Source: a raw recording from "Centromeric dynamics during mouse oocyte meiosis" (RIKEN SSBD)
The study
The collection holds confocal time-lapses of mouse oocytes in meiosis, made to follow SUMO, PIAS ligases, Sgo2 and PP2A at centromeres, and centromeric cohesion. Sgo2 (shugoshin 2) is known as a protector of centromeric cohesion.

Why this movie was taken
It is one of several recordings of oocytes expressing Sgo2-SunTag. Left panel: fluorescence, with Sgo2-SunTag in green and H2B-mCherry (chromosomes) in magenta, a maximum projection of 10 planes 2.5 µm apart, so depth is lost and objects at different heights can overlap. Right panel: transmitted light, middle plane only. Field 30 µm, 0.085 µm per pixel; 141 frames about 2.1 min apart, 0 to 293.9 min. Time zero is the start of the file; the meiotic stage there is not recorded. No mouse strain, genotype or drug treatment is given. Whole-field jumps are probably microscope re-centring. Images are smoothed (gamma 0.8) with one fixed contrast per channel, so weak signal may be mostly background; bleaching is uncorrected. Seven frames are missing and black.

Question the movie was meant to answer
Not stated; probably, where is Sgo2 relative to the chromosomes, and do its signal and the chromosome arrangement change over time?

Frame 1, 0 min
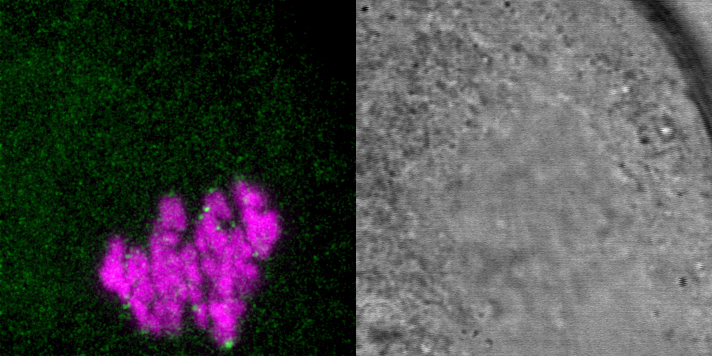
The oocyte holds condensed chromosomes inside a large cell, and its task is to divide them twice while keeping the right parts attached. In meiosis I, each bivalent joins two homologues, held together by cohesin along the arms beyond crossovers. Separase cuts that arm cohesin at anaphase I. Sgo2 recruits the phosphatase PP2A to centromeres, keeping the cohesin subunit Rec8 dephosphorylated and uncuttable there, so sister chromatids stay paired until meiosis II. Mouse chromosomes are telocentric, so centromeres lie at chromosome ends. The recording can test whether tagged Sgo2 stays at those ends as the chromosomes rearrange.

At the start, the H2B-marked chromosomes are already condensed into thick, roughly parallel bodies, grouped in a broad, uneven cluster about 14 µm deep along their common axis. They lie in a granule-poor zone of cytoplasm with no visible nuclear boundary, probably the spindle region, some distance beneath the cortex. Such parallel, stretched bodies fit bivalents under tension in metaphase I, probably late, as other oocytes of this series look shortly before anaphase I, although the stage is not recorded. Sgo2-SunTag forms about a dozen clear foci, mostly at chromosome tips and edges, as expected for centromeres; projection could misplace some. The foci are fewer than 40 centromeres, so many are probably merged or too dim to see. The weak cytoplasmic haze may be unbound reporter or background.

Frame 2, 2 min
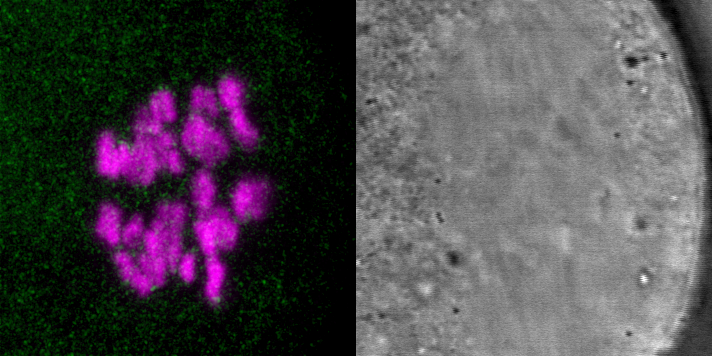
The oocyte has probably entered anaphase I: the H2B-marked cluster has split into two facing groups with a clear gap on one side, and its pole-to-pole span has grown from about 14 to 20 µm. Separation this fast suggests that separase has cut arm cohesin, freeing homologues for the spindle to pull apart. Faint fibres run along the separation axis in the granule-poor zone, supporting a spindle there. Segregation looks uneven: a few chromosomes remain between the groups on the cortex-facing side, either lagging or only appearing central in projection.

Sgo2-SunTag is weaker, with faint foci at a few outward tips, where pole-leading centromeres would lie. The dimming could reflect Sgo2 release or depth, so retained protection of sister centromeres remains unproven.

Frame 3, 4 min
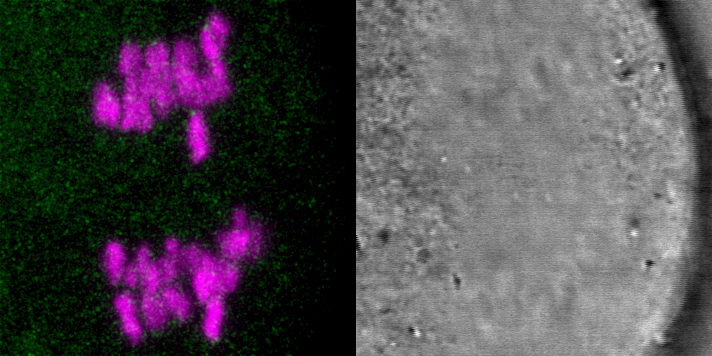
The oocyte is now clearly in anaphase I, and the spindle is moving the two chromosome sets apart quickly. Their centres have gone from about 9 to 16–17 µm apart in one interval, roughly 3.8 µm/min in total, with a clear gap between them. Such even movement implies that most homologues have lost arm cohesion together. Pulling by kinetochore fibres and spindle elongation could both contribute, but the microtubules are not labelled.

One chromosome stretched along the axis trails the set it seems to be joining, and another projects inward from the opposite set. The first is probably the chromosome that lay between the groups earlier, so it was late rather than permanently stuck.

Sgo2-SunTag is nearly lost, but a handful of faint foci remain: one near the trailing chromosome's pole-facing tip and others at the foremost tip of each set, where telocentric centromeres should lead. Some Sgo2 therefore probably still sits on centromeres as the homologues part. The spindle runs roughly parallel to the nearby cortex, which shows no furrow yet.

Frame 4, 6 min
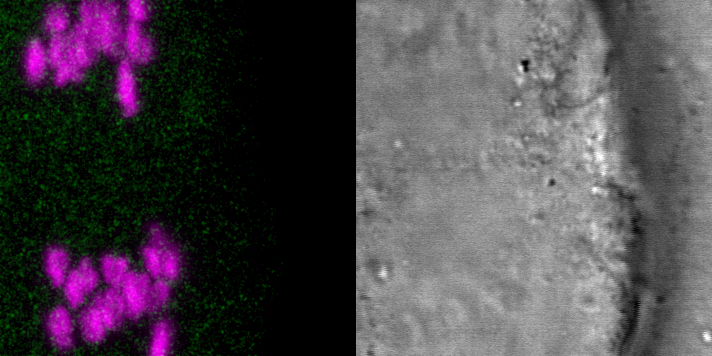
The oocyte continues anaphase I, but its spindle now separates the homologue sets more slowly. Matching recognisable chromosomes gives nearly 5 µm of added separation, or roughly 2.3 µm/min against about 3.8 before; this is measured between the sets, so the whole-field shift does not affect it. Slowing would fit kinetochore fibres nearing the end of their shortening, leaving spindle elongation to do more of the work, but unlabelled microtubules cannot show this.

The trailing chromosome keeps pace with its set without closing much of its lag, so it is probably attached to that pole. On the opposite set, the inward projection shortens as its chromosome catches up. No chromosome mass remains between the sets, so nothing visibly resists segregation.

Sgo2-SunTag shows no convincing centromeric foci, only cytoplasmic haze, so any protein still guarding sister cohesion is below detection. The nearby cortex looks straighter and rougher, perhaps from early cortical remodelling or a changed optical plane; no furrow is clear.

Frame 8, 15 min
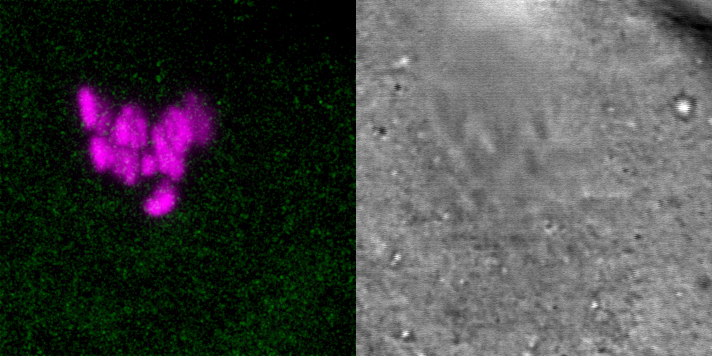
The oocyte has moved from segregation into cytokinesis: a furrow has formed in the cortex between the two chromosome sets. The nearby cortex dents by about 8 min and folds into a deep notch by 10 min, so the roughening at 6 min was probably an early sign of it. In other oocytes, midzone signals activate RhoA, which drives an actomyosin ring. A faint line runs inward from the notch, perhaps the spindle midzone. Only one side of the furrow is visible, so closure is unproven.

The sets kept separating until about 10 min, now at roughly 1 µm/min, probably mostly by spindle elongation. The other set then leaves the field as the view shifts. The set still in view lies amid abundant granular cytoplasm, probably the side that stays in the egg, and stays broad and arced, its outer chromosomes trailing. Its pole-leading chromosome curves, then looks shorter and tilted, probably by turning.

Sgo2-SunTag still shows no convincing centromeric foci.

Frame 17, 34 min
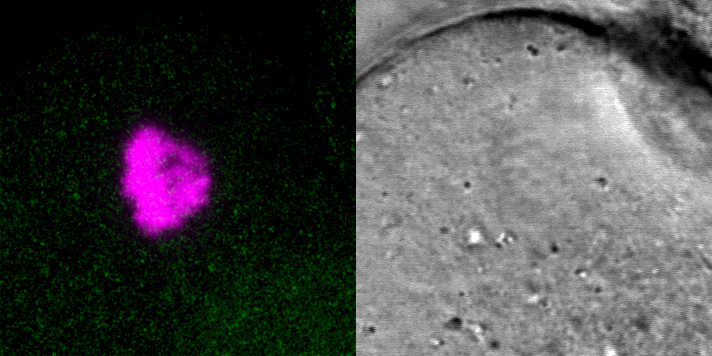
The retained chromosome set has gone from anaphase into telophase I, pulling together into one compact mass. The H2B-marked bodies, still separable at 15 min, close up in order: the pole-leading chromosome merges by about 21 min, and the trailing outer one draws in more slowly, until 29–34 min. The set narrows from about 11.5 to 7.5 µm. Shortening fibres near the pole and stickier chromosome surfaces as Cdk1 activity falls could both contribute. A dim central gap from 27 min suggests a ring around the spindle axis, though tilting could also expose it. No nuclear boundary appears, and mouse oocytes normally enter meiosis II without rebuilding a nucleus.

A cleft now separates the rounded cortex over this set from a neighbouring lobe, probably the forming polar body, but complete abscission is not shown.

Sgo2-SunTag still forms no clear centromeric foci; the packed chromosomes would also make faint ones harder to place.

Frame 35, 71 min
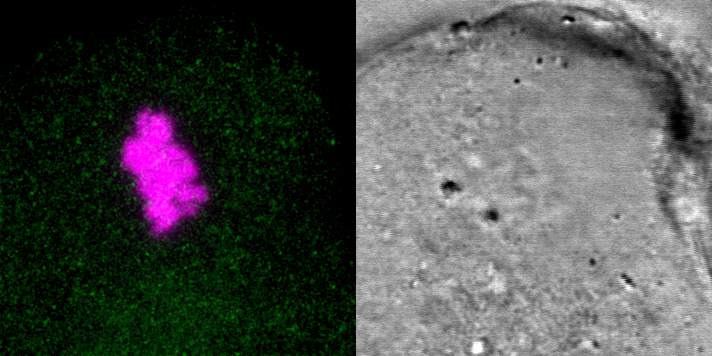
The egg is probably passing from telophase I into early meiosis II, with no interphase between. The H2B-marked chromosomes stay condensed and form no nuclear outline, consistent with Cdk1 activity rising again before chromatin can decondense. The mass changes little until 40 min, then its dim centre fills by about 59 min. By 65–71 min it is a knobbly bar about 11 µm long and 5 µm wide, lying roughly across the direction of the polar body. Knobs along its edge suggest chromosomes loosening from the packed clump as a new spindle begins to order them. A plate tilting toward edge-on view would look similar, so metaphase II alignment is not established.

The cortex beside the presumed polar body rounds outward, and smooth, granule-poor cytoplasm lies between it and the chromosomes. That zone may hold spindle remnants or new microtubules.

Sgo2-SunTag haze looks slightly stronger across the cytoplasm, perhaps from continued synthesis or a changed view, but no centromeric foci have returned.

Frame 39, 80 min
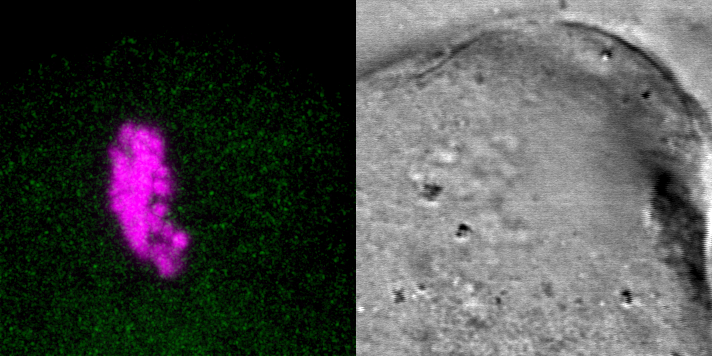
The egg is probably entering prometaphase II: the clumped H2B-marked chromosomes are loosening and spreading as a new spindle takes hold. One cluster leaves first, from the end of the mass, projecting by 73 min and reaching about 3 µm into the granule-poor zone facing the presumed polar body by 76 min. It still juts out at 78 min, then lies against the end of the mass by 80 min, a reversal that fits microtubules pushing and pulling on newly freed chromosomes. By 80 min the mass has lengthened from about 11 to 13–14 µm into a curved bar. Small rounded bodies, separated by gaps, line its concave side, facing the same zone. Tilting alone would not readily explain these gaps and the cluster's independent movement, so the case for real loosening is stronger than at 71 min. The timing is ordinary: in normal mouse oocytes, chromosomes individualise about 80 min after anaphase I begins (PMC6680117).

The uneven bar is not yet a metaphase II plate. Sgo2-SunTag may be starting to return: three faint specks sit on the mass at 78 min, and the signal over the chromosomes now slightly exceeds the cytoplasm around them. None of the specks is clear at 80 min, so lasting centromere binding is not yet shown.

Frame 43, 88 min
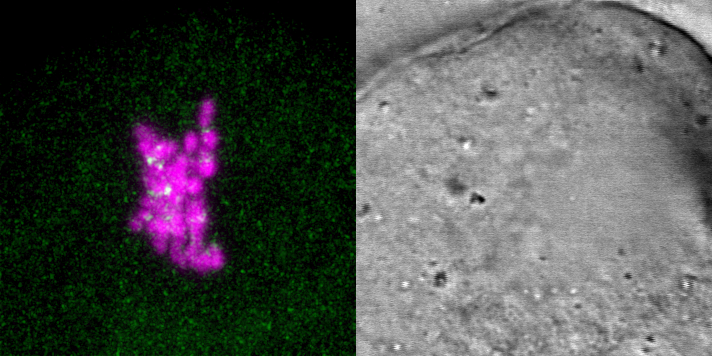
The egg is now in prometaphase II, and Sgo2-SunTag is returning to its chromosomes as they break out of the clump. By 82 min one end of the mass tapers outward and a small body protrudes from its side. By 84 min clefts divide it, and by 88 min many short H2B-marked bodies are separately visible, some in a chain facing the presumed polar body. The group now spans about 15 by 8 µm, and this irregular spread suggests attachments still being made and corrected rather than a plate.

Faint Sgo2 specks appear at 82–84 min, then several bright foci by 88 min, some paired, mostly within the group. Cytoplasmic haze hardly changes, so renewed centromere binding is more likely than reporter build-up alone, and the earlier absence probably reflected low binding. In other cells, Bub1 phosphorylates histone H2A to recruit shugoshin; kinetochores reactivating Bub1 could explain this. Projection prevents firm assignment of foci to centromeres, and PP2A activity is not shown.

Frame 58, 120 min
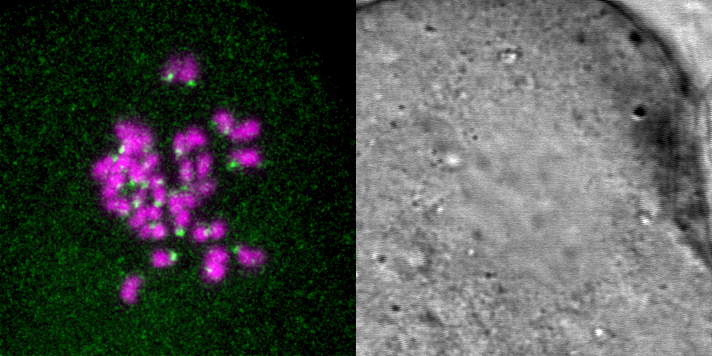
The egg is still in prometaphase II, and its chromosomes have scattered rather than forming a plate. The H2B-marked group spreads from about 15 by 8 to 21 by 15 µm, mainly as single bodies leave its ends: two reach one side by 99 min and others the opposite side by 105 min. By 120 min the main group is also loosely split by a gap. With no ordered movement of two sets, this is probably microtubules pushing and turning weakly attached chromosomes, not anaphase II. Scatter alone is not abnormal here: in normal oocytes a few chromosomes wander up to 15 µm from the centre early in prometaphase II (PMC6680117).

Separation now makes Sgo2-SunTag's position clearer, strengthening the centromere reading. Many isolated chromosomes carry a focus at one end, as telocentric chromosomes should, and several foci face the main group while the arms point outward. Probably the spindle holds centromeres inward as it pushes arms away. Some paired lobes meet at a focus and could be joined sisters. But most isolated bodies are short rods, about 2.8 by 2 µm, holding roughly half the H2B expected for a sister pair, and about 30 bodies can be told apart by 118–122 min against 20 expected pairs. Many are therefore probably already single chromatids, although projection and unequal chromosome sizes limit the estimate.

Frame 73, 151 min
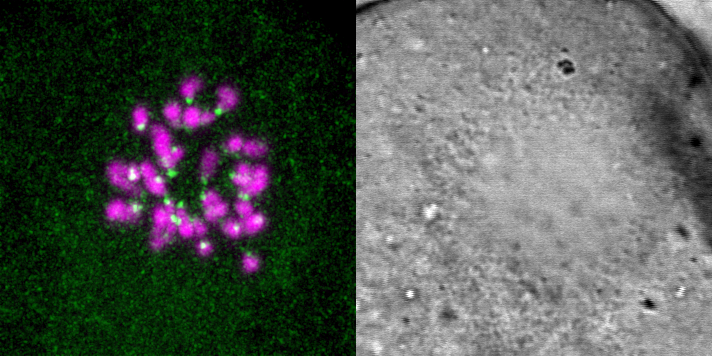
The egg remains in prometaphase II, but the scatter of its chromosomes is giving way to order: they are gathering into a rosette, probably around the young spindle. The H2B-marked group tightens unevenly from about 21 by 15 to 17 by 14 µm as outlying chromosomes rejoin, first on one side by about 130 min and then on the other by 141–147 min. A hollow several µm wide is clear by 151 min.

Sgo2-SunTag foci persist, many on the inner ends of chromosomes, some rimming the hollow, while arms point outward. In mouse meiosis I, chromosomes form a similar belt around the spindle, but live tracking of normal oocytes found no such belt in prometaphase II (PMC6680117). Chromosomes covering a microtubule ball, flattened by projection, are thus at least as likely as a belt seen end-on. The smoother granule-poor zone fits either.

No plate has formed, although normal oocytes complete congression in about 70 ± 20 min (PMC6680117), so alignment is becoming late. No pair of separating sets appears, so this is not anaphase II. Persistent Sgo2 shows that the protector is still bound, not that sisters are still joined.

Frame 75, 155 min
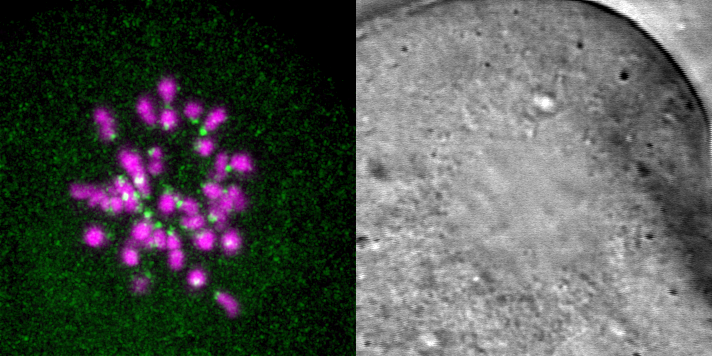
The egg remains in prometaphase II, and its spindle is still rearranging chromosomes rather than tightening them steadily, so the gathering at 151 min looks more like one phase of a fluctuating arrangement. In about 4 min, the H2B-marked group expands from roughly 17 by 14 to 21 by 16 µm. Bodies shift relative to one another, beyond the whole-field movement, although spindle rotation could contribute. The hollow becomes irregular as chromosomes occupy its middle, which favours chromosomes scattered over a microtubule ball rather than a stable belt seen end-on.

Despite this movement, Sgo2-SunTag stays at chromosome ends. One outlying chromosome drifts outward with its focus toward the group and its arm trailing away, probably because arm-pushing forces outweigh the pull on its centromere. The expansion separates more than 30 bodies, mostly short rods, against 20 expected sister pairs, which fits many sisters having come apart. Several paired lobes still meet at a focus, and some foci lie about 1 µm apart; these could be joined sisters or neighbouring chromosomes. No separating sets indicate anaphase II.

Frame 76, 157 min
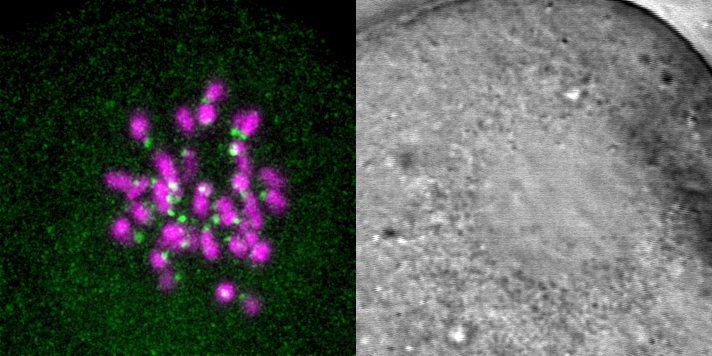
The egg remains in prometaphase II. Its chromosome group has stopped expanding, but individual chromosomes are still changing position. The H2B-marked group keeps its span of about 20 by 15 µm. Part of the movement is the group turning by a few degrees, with cytoplasmic granules shifting the same way, so not every displacement is microtubule-driven.

Local changes go beyond that turning. One chromosome slips roughly 1.5 µm outward from the main group toward the existing outlier, which does not drift farther. Elsewhere, two lobes swing closer together while the Sgo2-SunTag focus at each inner end stays beside its partner, now under 1 µm apart. They could be sisters closing their splayed arms around joined centromeres, though neighbouring chromosomes or tilting could look the same.

Such uncoordinated movement fits kinetochores still testing attachments while other microtubules push arms. Sgo2 remains at chromosome ends, and no sets separate, so this is not anaphase II. Bound Sgo2 alone does not show that cohesion is safe: in mouse oocytes, cohesin is not robustly protected in metaphase II despite its protection in meiosis I (PMC12436617).

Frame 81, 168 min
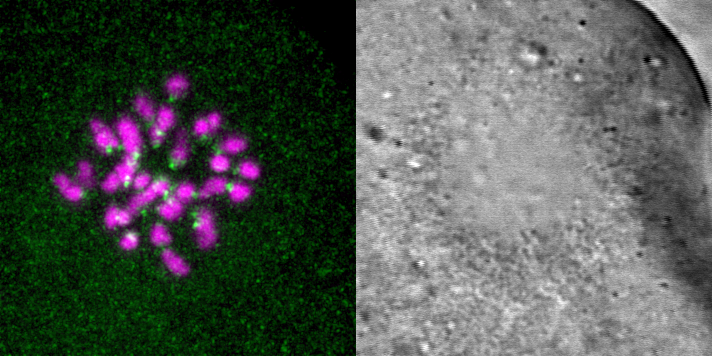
The egg remains in prometaphase II, but its spindle has retrieved the outlying chromosomes and restored a more radial arrangement. The H2B-marked group changes from about 20 by 15 µm to a rounder 17 by 17 µm. The stragglers return in order: at 162 min a pair of lobes forms a V beside the group and then closes in by 164 min, while the last outlier follows by 166–168 min. Renewed pulling at their centromeres is probable, since the V's Sgo2-SunTag focus faces the group while its lobes trail, although spindle rotation could shorten some distances in projection.

Many arms now point outward around an irregular central gap, with Sgo2 foci on their inner ends. The group's centre matches the granule-poor zone, supporting a spindle there. Meanwhile, a pair of lobes projects from another side by 168 min, so gathering is still uneven. Chromosomes crossing the middle leave belt or microtubule ball unresolved. No sets separate, and Sgo2 persists.

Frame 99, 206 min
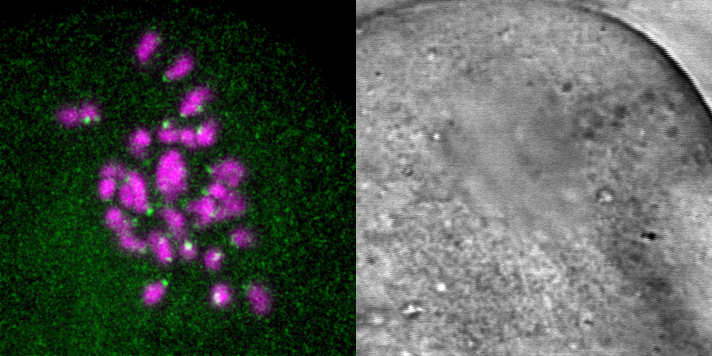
The egg is still in prometaphase II, and its chromosomes are scattering again, this time along one axis, so the gathering at 168 min was temporary. The H2B-marked group flattens to about 18 by 13 µm at 174 min, loses single chromosomes from its edges by 181 min, and stretches to about 27–28 µm long by 199–202 min before easing to 26 by 13 µm. The granule-poor zone also lengthens, which suggests the round microtubule mass is becoming an elongated spindle, with polar ejection forces scattering chromosomes toward its ends.

This is not anaphase II: there are no two coherent sets, and several outliers have Sgo2-SunTag foci facing the group with arms trailing outward, whereas segregating chromatids should lead with their centromeres. Roughly 30 bodies are distinguishable, more than the 20 sister pairs expected, and isolated ones hold little more than half the H2B expected for a pair. Splayed arms may be counted separately, but many are probably prematurely separated sisters. Sgo2 foci weaken by about a fifth between about 180 and 206 min, from partial loss, depth or bleaching.

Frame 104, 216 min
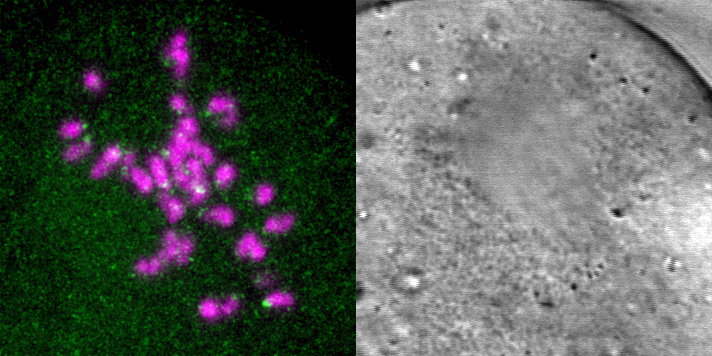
The egg stays in prometaphase II, and its spindle is spreading single chromosomes widely without aligning them. The H2B-marked group remains about 24–26 µm long and widens slightly, from about 13 to 15 µm, as small clusters leave a crowded middle. The farthest chromosomes stay near the ends of the still-elongated granule-poor zone, and a few have Sgo2-SunTag at their inward tip, as expected if polar ejection forces are pushing the arms.

Two adjoining lobes at one edge, possibly sisters, move from about 1.6 to 4.4 µm apart, fastest after 212 min. Meanwhile, the dimmer one closes up with another body, with Sgo2 between them by 216 min. This could be a sister pair coming apart, or chance neighbours changing partners, so touching lobes are weaker evidence for cohesion than earlier notes suggested.

Sgo2 foci keep fading, by roughly a fifth between 206 and 212–216 min, while the cytoplasmic haze does not fall. Less Sgo2 per centromere, bleaching of bound reporter, or chromosomes moving out of the imaged planes could each explain this. With no two sets moving apart, this is not anaphase II.

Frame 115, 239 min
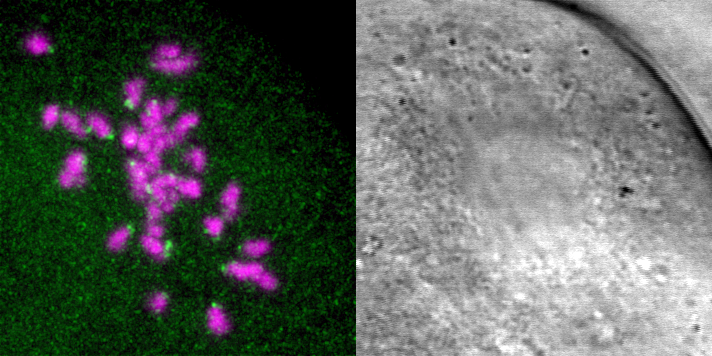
The egg remains in prometaphase II, but its scattered chromosomes are sorting into a central band with stragglers on two opposite sides. By 220 min a gap isolates several near one end of the granule-poor zone, and others stay at the opposite end; the widest separation between chromosomes jumps from about 23–24 to 28 µm by 218 min and then holds. By 239 min the crowd between them is a ragged band about 15 by 7 µm. It may be a poor equatorial arrangement with unaligned chromosomes near both poles, though the spindle is unlabelled.

Many stragglers have Sgo2-SunTag at their inward end, fitting centromeres held near a pole while arms are pushed beyond it, not two sets segregating. Foci brighten partly from 218 min, so some of the dimming at 216 min was temporary, but they stay about a third below their brightness at 130–150 min. More than 30 bodies are distinguishable around 227 min, many of them single rods. This supports premature sister separation despite bound Sgo2; splayed arms still prevent proof.

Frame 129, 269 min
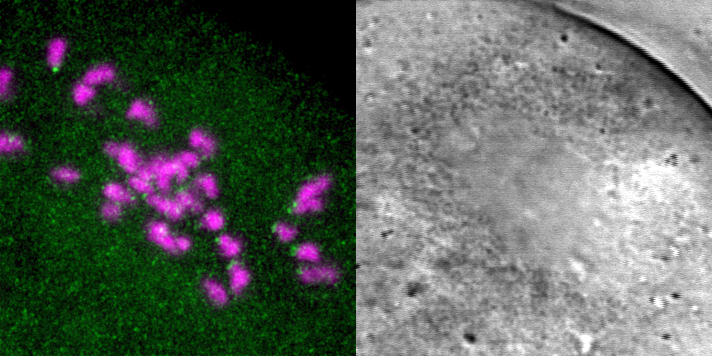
The egg remains in prometaphase II, and its spindle is losing the rough order of 239 min. The central band did not mature into a metaphase plate: it loosens by 250–254 min, single H2B-marked bodies trail from both ends, and by 269 min an irregular core about 10 µm across remains. Stragglers on one side form an arc by 250–258 min, probably around a spindle pole, leaving a mostly clear zone between arc and core. The overall span stays near 28–30 µm until about 265 min, then reaches about 32 µm, with chromosomes at the field edge.

Several stragglers still carry Sgo2-SunTag at their inward ends with arms outward, and the core stays between them, so this is not anaphase II. At 250 min more than 30 bodies are distinguishable, mostly short rods; the count is no higher than at 155 min, so the excess is long-standing rather than new. Single chromatids cannot balance pulls from both poles through paired sister kinetochores; oocytes without Sgo2, whose sisters part in anaphase I, likewise form no tension-bearing attachments in metaphase II (PMC5612927). That would explain failed alignment. If so, visible Sgo2 does not guarantee cohesion. Foci fluctuate from frame to frame but fade slowly overall.

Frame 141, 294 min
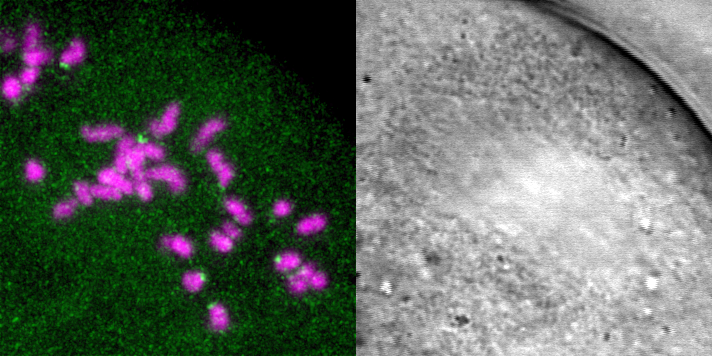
The egg ends the recording still in prometaphase II, its spindle reshuffling scattered chromosomes without building a plate, about 200 min after the chromosomes separated; normal oocytes need about 70 ± 20 min to align them (PMC6680117). The core stretches into an uneven chain by 286 min, and from 290 min its members split between a compact star with arms outward and a loose trail toward the opposite pole region. Small groups remain at both ends, at least 33 µm apart and cut by the field edge. These unequal groups with chromosomes between them are not anaphase II.

Sgo2-SunTag foci persist at chromosome ends, though only about half as bright as at 130 min, and their direction hints at attachment. Most outliers' foci face inward, but at 281–286 min a chromosome between the core and one outer group carries its focus toward that group, away from the core. It may be attached to a nearby pole only, with other stragglers pushed beyond that pole.

More than 30 bodies remain distinguishable at 281 min, a stable excess that fits prematurely separated sisters, although splayed arms still prevent proof. Sgo2 thus remains chromosome-bound without ensuring alignment; whether the cause is treatment, genotype or the reporter is unknown.

